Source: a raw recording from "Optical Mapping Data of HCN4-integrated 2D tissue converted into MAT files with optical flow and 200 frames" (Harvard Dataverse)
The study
The authors filmed cultured 2D cardiac tissue, described as HCN4-integrated (HCN4 is a pacemaker channel), with a high-speed optical mapping camera and computed optical flow (not shown). The project README lists neonatal rat ventricular cardiomyocytes and calcium imaging; both are inferred to apply here. The deposit holds 25 recordings.

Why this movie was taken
It is one recording of that collection, not chosen for its content. File-name code 2 is undocumented (perhaps dish or camera position); recordings sharing a code are probably mostly repeats of one tissue. Single panel; grey level is the authors' normalised signal, brighter meaning higher calcium (inferred), fixed contrast -0.4 to 1.0. It shows change over time, not anatomy or single cells. The baseline was removed, apparently by a temporal high-pass filter, so darkening after a bright phase and slow recovery may be artefacts; dark grey may be resting tissue or no tissue. A 3 x 3 pixel spatial filter is listed. The 300 frames are each the mean of two stored frames (201-800 of 4,000); 164 x 164 pixels enlarged 2x. Frame rate, pixel size, indicator, HCN4 cell location and any pacing or drug are unknown.

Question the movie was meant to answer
None is stated; a fair one is how, if at all, the calcium signal changes across the field over time.

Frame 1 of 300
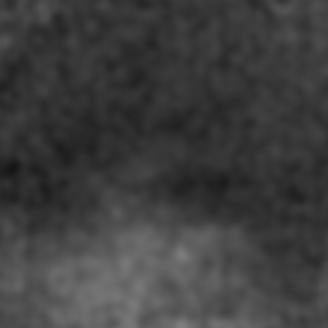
The system is a cultured cardiac sheet, probably neonatal rat ventricular myocytes, that works as one excitable tissue. In such myocytes, an action potential opens L-type calcium channels, and the entering calcium triggers a larger release from the sarcoplasmic reticulum through ryanodine receptors. SERCA and the sodium-calcium exchanger then clear it. Gap junctions pass depolarising current to neighbours, so each beat normally crosses the sheet as a calcium wave. HCN4 carries the inward "funny" current, activated by hyperpolarisation, that helps pacemaker cells drift to threshold; cells carrying it could make part of this sheet beat by itself, though their location is unknown. The recording can show where calcium rises first, how it spreads and whether it repeats.

Right now the sheet is not uniform: cells across one side hold moderately raised calcium, while most of the remainder sits near or slightly below baseline. The raised zone is broad and fades gradually into its neighbours, as expected of many coupled cells sharing a transient rather than isolated cells firing. Its level is well below the top of the scale, so these cells could be starting a transient or finishing one, and a single frame cannot separate a wave arriving from one leaving. The quiet area may be resting, recovering or, in places, empty of cells, and the filtering could deepen its darkness.

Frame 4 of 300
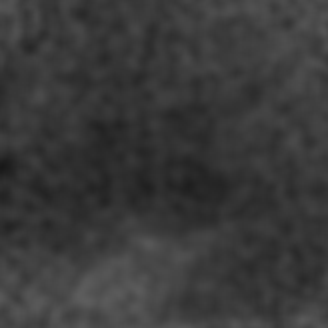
The raised cells are finishing a calcium transient, which settles the question left open at the first frame: calcium falls steadily through the interval and no new front enters the quiet tissue. In ventricular myocytes this phase begins as ryanodine receptors close and SERCA returns calcium to the sarcoplasmic reticulum, with the sodium-calcium exchanger expelling the rest; that is probably happening here, though indicator unbinding may also shape the decay.

Recovery is uneven. Cells bordering the quiet tissue and along one flank reach near-baseline first, leaving a smaller, dimmer patch near the field's edge. The flank and border cells may have fired earlier, so that the wave's tail is withdrawing toward that edge. However, a graded transient decaying everywhere at the same rate would also shrink this way, so the direction of travel remains unproven. The far quiet tissue brightens very slightly, more likely the filtered baseline recovering than a new beat.

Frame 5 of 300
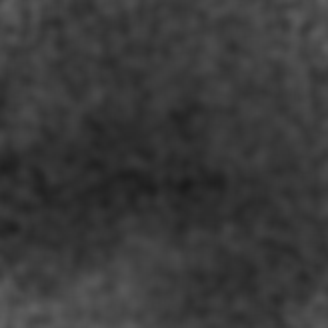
The cells that fired last are still clearing calcium, so this is a continuation of the same decay, with no new beat. The remaining raised patch dims slightly again, most clearly along its border with the quiet tissue, where cells that were still raised one frame ago now approach baseline. The cells nearest the field's edge keep the most signal.

The lowest signal lies in a band just beyond that border, while tissue farther away sits slightly higher. A wave's tail moving toward the edge could leave this order: late-firing cells still raised, the next cells in the trough, and earlier ones already back near baseline. That modestly favours a travelling wave over uniform decay, but the baseline filter could produce the trough itself, and the differences are close to the noise. No site shows a calcium rise that would mark the next beat's origin, so any pacemaker role for HCN4 cells remains untested here.

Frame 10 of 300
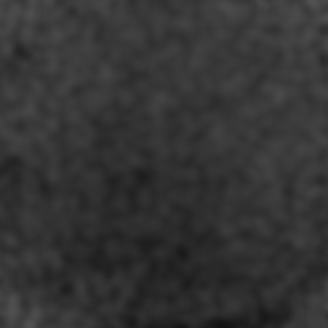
The sheet has finished its beat: the last raised cells clear most of their remaining calcium early in the interval, and the fall then slows as they near baseline, as expected when calcium removal by SERCA and the exchanger slows as less calcium is left. Only slight signal persists in a small corner patch at the field's edge.

The lowest signal has moved with this recovery. The trough beyond the old border becomes shallower while cells nearer the edge, raised at the start, become the lowest. The filter may create the undershoot, but its position should still follow the order of recovery. A graded transient decaying in step everywhere would not shift it, so a wave that travelled toward the edge is now better supported, though longer-lasting transients in the edge cells could give the same order.

No cells begin a new rise. The tissue is in the quiet interval between beats, probably regaining excitability, and any HCN4-driven depolarisation would be invisible to a calcium signal until cells reach threshold.

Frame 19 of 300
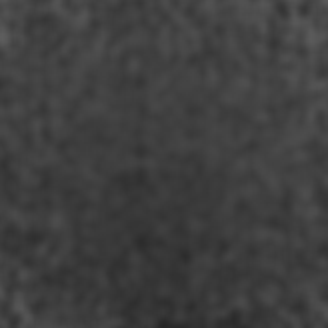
The sheet stays in the quiet interval between beats, and its cells become more alike. The late-recovering cells toward the edge, which held the lowest signal, climb slowly back toward the level of the rest, so the trough is now faint. Calcium in resting myocytes would simply stay low and flat, so this gentle, front-free rise is more likely the baseline filter relaxing than calcium entering cells. The order still fits the earlier reading: tissue far from the edge levelled out first and the edge cells last.

The fine mottling rearranges from frame to frame and marks noise, not sparks or single-cell firing. The corner patch keeps a slight, flickering excess too weak to call residual calcium. No cells form a growing focus, so the next beat's origin is still unseen. Meanwhile, ryanodine receptors are probably regaining readiness and the sarcoplasmic reticulum its releasable calcium, neither of which this signal can show.

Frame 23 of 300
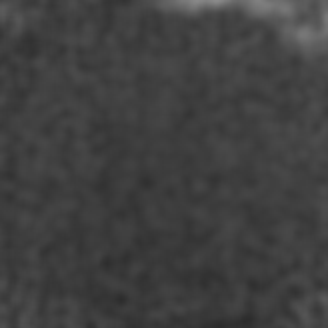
A new beat is reaching the field: cells along the border opposite the late-recovering edge begin to raise calcium, ending the quiet interval. The rise first stands out in a few cells at one corner a frame earlier, then in most of a strip along the adjoining border, with a sharp boundary to tissue still at baseline. Unlike the earlier mottling, it grows and stays connected. It appears within one or two frames, whereas the last transient's tail took at least seven to fade. An onset that quick is expected when L-type calcium entry sets off ryanodine receptor release together in many coupled cells.

The entry side fits the earlier inference that the last wave travelled across the field toward the opposite edge, so both beats may share a route. The broad strip suggests a front arriving from outside, though a source just at or beyond the border is possible. The first visible cells therefore need not be the pacemaker, and HCN4's role remains open.

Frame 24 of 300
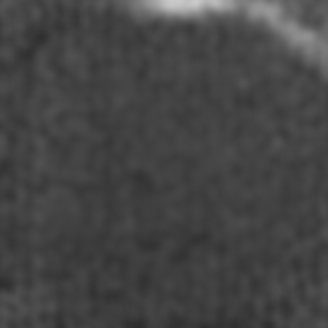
The new beat is now spreading into the resting sheet while the first cells to fire build their calcium transient. Border cells brighten strongly within one frame and the active strip lengthens along the border, but it reaches only slightly deeper. Around the adjoining corner, cells form an oblique band whose leading side has moved visibly inward, with tissue ahead still at baseline. This order supports a propagating wave: current through gap junctions probably brings each neighbour to threshold, and its own L-type entry and ryanodine receptor release follow.

Behind that band, the outermost corner stays only slightly raised. Its cells are unlikely to have fired and recovered already, because the last transient took several frames to decay; weaker release there, sparse cells or edge normalisation is more likely. Strip and band are separated by a faint gap, so the front may be uneven or contain more than one entry point. The wave's origin remains unresolved.

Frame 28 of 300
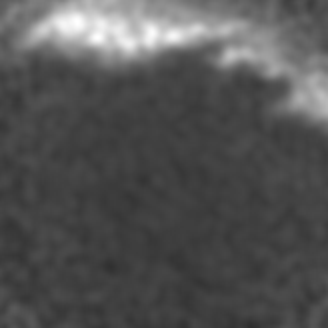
The calcium wave is advancing into resting tissue as one continuous but uneven front. The gap between strip and band closes within a frame, so separate entry points are no longer needed, although a ragged step remains where they joined. Each newly recruited row of cells rises sharply, while tissue ahead stays at baseline until the front reaches it, as expected for regenerative excitation passed through gap junctions. The lagging stretches probably reflect weaker coupling or less excitable cells.

Activity sweeps along the border toward its far corner about five times faster than it moves inward, so cells at that corner fire last along the entry side, about five frames after the first. That ratio is probably too large for conduction along one cell axis alone; a slanted front arriving from outside fits better. Calcium peaks highest in the strip and stays lower in the band, perhaps from differences in release or indicator loading.

Behind the front, the border cells already dim markedly within a few frames, so clearance follows closely. Cells in the outermost corner, where the wave began, are already close to baseline, but they never rose far, so low amplitude as well as recovery explains their weak signal.

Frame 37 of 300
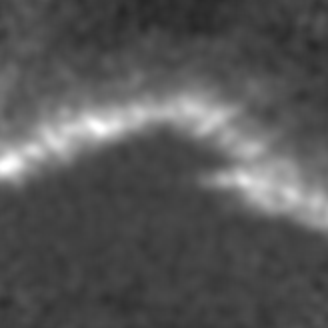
The calcium wave now spans the whole sheet and moves inward toward the late-recovering edge, but not at one speed. Cells along both flanks are recruited fastest, while the middle advances roughly a third less and bends the front into a shallow arch. Currents from the two sides should converge on such a lagging stretch and help it catch up, so its deepening lag suggests weaker coupling, lower excitability or less favourable cell alignment there.

On one flank, a tongue of cells has fired ahead of its neighbours, leaving a notch still at baseline beside it. Current probably found a better-coupled path there; the notch could be slow or sparse tissue.

The brightest band narrows as it travels. Slower conduction or a shorter calcium peak could cause this. Cells behind it fall through a dim tail to near or below baseline, the deepest dip probably filter undershoot. This supports one travelling wave, with no second focus ahead.

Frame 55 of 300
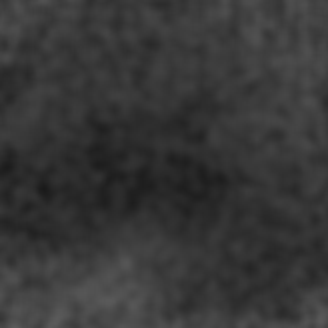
The sheet completes its beat as the wave runs into its own flank. The tongue merges with the lagging middle and the notch cells fire, so that tissue is slow but excitable, not empty as I had allowed. The leading flank then races to the far edge and hooks back along it, enclosing a shrinking pocket of resting cells between converging fronts. The whole pocket is raised a few frames later. The hook is continuous with the flank, so a second focus is unnecessary, though excitation from beyond the edge could have helped.

No front emerges from the meeting place. Where waves collide in cardiac tissue, each meets refractory cells, probably because their sodium channels are still inactivated, and both die out. The pocket's calcium then falls almost to baseline, leaving the middle lowest, partly filter undershoot.

The last beat's decay resembled this one, suggesting roughly 50 frames per cycle. Calcium alone cannot say whether HCN4 sets that rhythm.

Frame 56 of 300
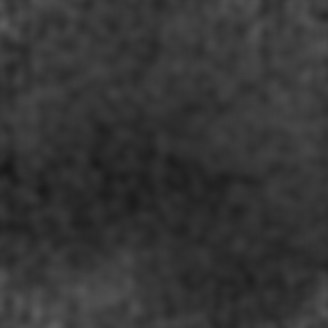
The last cells to fire are still clearing calcium, and no new beat has begun. The weak patch near the late-recovering edge dims and draws back toward that edge within one frame. Cells on its inner side have now almost joined the low middle, where the signal barely changes. This slow, front-free fall fits the tail of removal by SERCA and the sodium-calcium exchanger, when little calcium is left to move.

The patch probably includes the pocket where the fronts met, so its cells recover last because they fired last, as after the previous beat. That repeat suggests both waves ended in the same region, although longer transients in these cells could add to the delay. The tissue farthest from that edge, which fired first, already sits near baseline with only flickering mottling, and no growing focus marks the next beat.

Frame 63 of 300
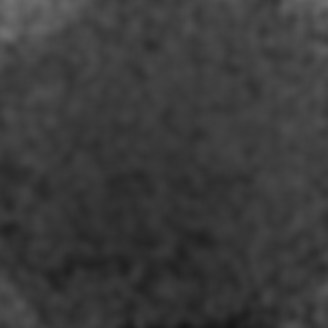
A new beat has begun while the sheet is only just finishing recovery from the last one. Cells at one corner of the border where the previous wave entered sit near baseline until the final frames, then rise together into a connected patch, well above the mottling. That abrupt onset fits L-type calcium entry triggering ryanodine receptor release in many coupled cells. The border's other corner brightens weakly and needs confirmation.

Before this, the last-firing cells complete their clearance: their residual patch fades within a few frames, and the trough moves from the middle toward the late-recovering edge, as after the first beat. The middle's slow return is probably filter relaxation.

The lead has changed corners: the cells now rising most strongly were the last along this border to fire in the previous beat, when the wave swept toward them. They fire again only about 36 frames later, whereas matching decay phases put the preceding cycle near 50. So the rhythm has quickened here, and this wave probably has a new source or route at or beyond the border, whether HCN4-driven, paced or a returning wave.

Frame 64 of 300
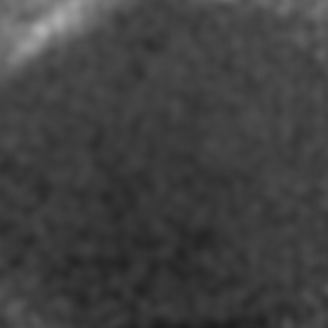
The new beat is now a propagating wave. Cells at the entry corner have raised calcium into a strong oblique band within one frame, and its sharp leading side has moved inward while the tissue ahead stays at baseline. The front is nearly straight rather than bowed around a visible focus, so excitation probably arrives from beyond the corner, with gap-junction current bringing each row to threshold.

The outermost corner is only moderately raised behind the band. It began to rise with the first cells and has not reached the band's level in either frame, as at the opposite corner in the previous beat. Low amplitude at both corners suggests a dim margin of the imaged field or sparse edge tissue rather than a local failure of release.

Cells at the border's other corner brighten further, and a faint rim appears between the corners, so that weak rise now looks real. It could be the same wavefront reaching both corners or a second entry. The rest of the sheet remains quiet.

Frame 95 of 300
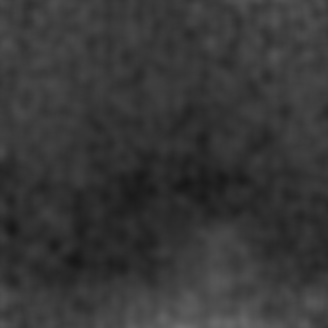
The sheet completes its third beat: a calcium wave crosses from the entry border to the opposite edge, then clears. The weak rise at the border's other corner was real. Cells there join the main band in one front with two slanted arms meeting at a trailing apex. The second arm stays dimmer, so its cells may release less calcium, be sparser or be less well imaged.

The two arms keep different time. Cells on the flank that now leads fire about 36 frames after their last beat, and cells on the other flank about 42. The interval changes over a fairly narrow zone between them. Two sources with their own rhythms would probably leave such a step, though one wave arriving by two routes remains possible. The middle strip again conducts at about two-thirds of the field's typical speed, so slow tissue there adds to the lag that converging arms would produce anyway.

The arms close on a shrinking resting pocket near the far edge, and no front leaves their meeting place, as expected where each meets refractory cells. Calcium lingers faintly there because those cells fired last.

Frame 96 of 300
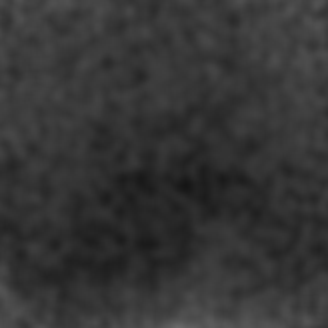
The last cells to fire are still clearing calcium, and the sheet has not started a fourth beat. The residual patch that reaches inward from the late-recovering edge dims slightly within this frame, mainly in its inner part, while cells right at the edge, including a small group at one corner, keep the most signal. This gradual loss without a moving front fits the slow tail of removal by SERCA and the sodium-calcium exchanger, though one frame's change is only a little larger than the noise.

The low band between this patch and the first-fired tissue hardly changes, and it may be partly filter undershoot. Cells along the entry border sit near baseline with shifting mottling. A slight excess at its corners is not growing into a connected patch, so it is not evidence of a new wave. Cells at the leading corner last fired near frame 63, so if their 36-frame interval repeats they should fire again within a few frames, while the other flank, at 42, should be later; this interval does not yet test either.

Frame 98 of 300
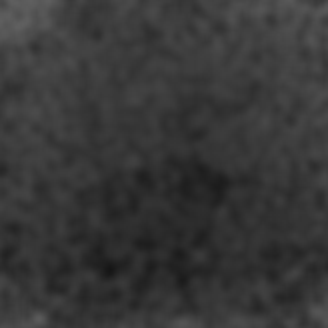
A fourth beat is beginning while the sheet finishes clearing the third. Cells at one corner of the entry border show a slight calcium excess at first, then form a connected, clearly brighter patch by the last frame. The patch grows and holds together as the mottling does not, so it is probably the start of L-type entry and ryanodine receptor release in a coupled group. It is still modest and no front has moved inward, and the border's other corner does not exceed its earlier flicker.

At the opposite edge, the last-fired cells lose most of their residue, and the trough spreads toward them, as after earlier beats.

This corner has now fired twice in a row at about 36 frames, so the leading rhythm is regular so far, even though the sheet as a whole is not: the other flank's last interval was about 42. A repeated entry here still fits HCN4-driven, paced or returning excitation, each of which could keep a steady interval.

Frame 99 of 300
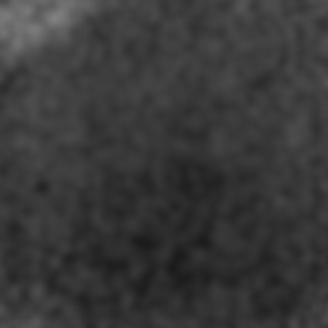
The fourth beat is confirmed: cells at the entry corner are raising calcium further and the activity has begun to spread. Their signal climbs clearly within one frame, and the patch now reaches farther along the entry border and somewhat inward. It ends at an oblique boundary, with tissue beyond it still at baseline. This fits L-type entry and ryanodine receptor release building in the first cells, while gap-junction current probably brings the next ones to threshold.

The outermost corner is again dimmer than the cells just inside it, even this early in the beat. That supports a persistently low signal there rather than rapid recovery, and it means the brightest cells need not have fired first.

The border's other corner shows no rise beyond the mottling, so its activation, if it comes, lags this one. At the opposite edge, the last-fired cells have nearly finished clearing calcium, so the sheet again starts a beat just as the previous one ends.

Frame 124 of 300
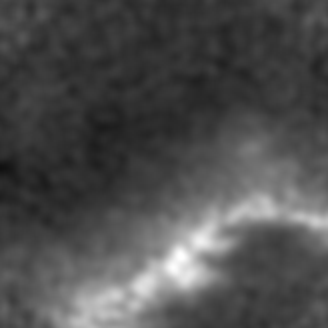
The fourth beat is crossing the sheet, and its two arms enter out of step. The wave from the entry corner advances at a nearly steady rate and has reached the far edge by the last frame. Cells at the border's other corner rise only about eight frames after it, whereas in the third beat both corners rose almost together. This late arm is dimmer and shorter, so the trailing apex where the arms meet now lies closer to its flank, and the last resting pocket is off to that side.

The slip has a simple cause: the leading flank has again fired after about 36 frames and the other flank again after about 42, so the second arm loses some six frames per beat. Two independent sources, the faster taking over more of the sheet each time, explain this best. One wave with an ever longer detour could imitate it, but would not readily explain why the now-lagging corner led two beats ago. Shifting arrival times move the apex, while the slow middle strip still delays whichever front crosses it.

The apex catches up late, flattening the angle into an arch, as expected when currents from both arms converge on it. First-fired cells have already cleared their calcium, and no fifth beat has begun.

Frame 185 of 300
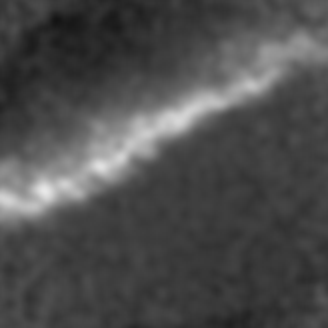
The faster rhythm has now taken over almost the whole sheet, and each beat crosses as nearly one wave. The front of the beat in progress matches the previous beat's 36 frames earlier, even in its bends and small forward bulge. Repeated irregularities of this kind probably reflect fixed differences in coupling, alignment or release among the cells, not noise.

The leading flank has kept its interval near 36 frames, so what changes is the second arm. Its flank, which had been firing every 42 frames, fired about 40 after its last beat in the preceding wave, and now falls into step. Cells at the border's other corner send in no distinct early front, and the oblique wave from the entry corner sweeps almost to that flank, leaving only a short, dim bend. In the preceding beat, resting tissue therefore ended in the far corner, where calcium cleared last, rather than in a wide pocket between two arms. A tiny pocket near the flank briefly lagged.

In coupled heart cells, a faster source excites a slower one before it can reach threshold by itself, and that probably happened here. Either source could be HCN4-driven, but this signal cannot show it.

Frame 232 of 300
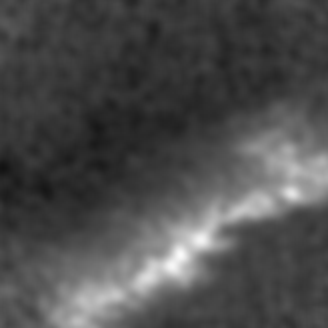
The whole sheet now follows one repeating beat. The wave in progress closely matches the one 36 frames earlier, down to its local bright spots, its forward spur and the raised patch left behind it near one flank. Successive beats also reach similar calcium levels, with no strong-weak alternation, so sarcoplasmic reticulum refilling and recovery of excitability probably keep pace with this rate.

The last completed wave ends in the far corner, where cells are still clearing calcium when the entry corner fires again. The new front then advances at a nearly steady rate. Midway, a tongue of cells fires ahead of its neighbours, leaving a lagging notch that soon catches up, which supports fixed differences in coupling or alignment.

The second arm survives only as a short bend at the flank, now locked about 15 frames behind the leading flank and repeating every 36. Locking is what complete capture should look like, so the bend need not mark a surviving rival. Other recordings, apparently of the same tissue, show the same bend with a slower, single-route rhythm, so it is probably just the way one wave rounds this flank. One stable pacemaker, external pacing or a fixed re-entrant circuit could all produce this regularity.

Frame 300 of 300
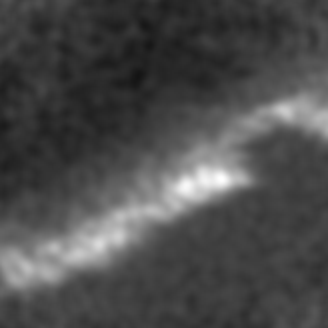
The sheet is holding its repeating rhythm to the end: a beat finishes in the far corner, and while those cells are still clearing calcium the next wave enters from the same corner as before and advances steadily. Its front matches the one 36 frames earlier, including the bright tongue and the short second arm bending in at the flank, and calcium peaks remain similar. Calcium handling therefore seems to keep pace, with no sign of alternation.

In the last completed beat, a notch of resting cells is left behind between tongue and second arm, then fires from its sides within about five frames; the same notch is open again as the movie ends. The raised patch left behind the front is therefore cells that fired late. Earlier beats had a comparable notch at the same depth but shifted sideways with the meeting point of the arms, so its depth probably belongs to the tissue and its sideways position to the wave's direction. A strip of fast crosswise conduction just beyond slower tissue would produce both tongue and notch.

Overall, the field goes from uneven two-arm entry to stable, one-directional propagation. No initiating focus or returning wave appears inside it, so HCN4 pacing, external pacing and re-entry outside the field remain possible.

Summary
The sheet behaves as one excitable tissue. In such myocytes, L-type calcium entry triggers ryanodine receptor release, gap junctions carry excitation to neighbours, and SERCA and the exchanger then lower calcium. The movie opens on the tail of one beat (frames 1-10), followed by eight waves, the last still crossing at frame 300. Calcium peaks about three to four frames after it starts to rise at a site, halves in about three more and is nearly gone seven to nine frames after the peak, partly reshaped by the baseline filter.

The first wave (from frame 22) came about 50 frames after the one before and swept along the entry border from one corner. From frame 63 the other corner led, and two arms met in the field with no wave emerging. The leading flank then fired every 36 frames to the end. The other flank fired every 42 at first, then 40, then 36. So the second arm slipped by some six frames per beat until, from about frame 185, one oblique wave drove nearly the whole sheet and the arm remained only as a short bend locked to it.

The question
Yes. The movie clearly shows the signal, inferred to be calcium, changing as repeated waves that cross the field. Frames 23-55 show entry, spread, convergence and recovery; frame 124 shows the arms out of step; frames 185, 232 and 300 show a fixed pattern repeating every 36 frames. Peaks decline by roughly a tenth to a fifth, mostly early, with no alternation.

It answers the cause only partly. Waves enter from the border with no initiating focus inside the field, so the source probably lies at or beyond it. HCN4-expressing cells can speed the beating of neonatal rat myocyte layers (PMC6337610), and such layers can also sustain re-entry at a stable period (PMC4452796); external pacing is a third possibility. Real time, speed and resting calcium cannot be obtained.

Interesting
1. Two rhythms competed and the faster won. The corner that led at frame 22 trailed by about eight frames at 106, because its flank repeated every 42 frames against 36. The area it controlled shrank beat by beat until both flanks kept 36. The shift is certain and capture of a slower source is likely; a lengthening detour is less so. Three other recordings, apparently of the same tissue, show nearly the late route with beats mostly 58-60 frames apart, so the early second arm and the fast rhythm are the exceptions, if their frame rates match. A wider field, or silencing either source by local ablation or an HCN blocker such as ivabradine, would test it.

2. Conduction is uneven in fixed places. A strip across the middle carries every wave at about 60-75% of the field's typical speed, and a faster strip beyond it sends a tongue sideways past a late notch. The pattern recurs in the other recordings, so it belongs to the tissue; the notch's sideways position moved with the meeting point of the arms. Local differences in coupling or alignment are plausible. Connexin-43, fibroblast and fibre-direction staining would separate these.

3. The map of bright and dim signal is fixed. One stretch of the leading flank gives the brightest signal and deepest dip in every kymograph beat, all four corners stay dim, and the other recordings show almost the same map. Dim corners probably mark the edge of a round imaged area; elsewhere, stronger release, denser cells, indicator loading or normalisation could explain it. Ratiometric calcium imaging with a caffeine pulse would help.

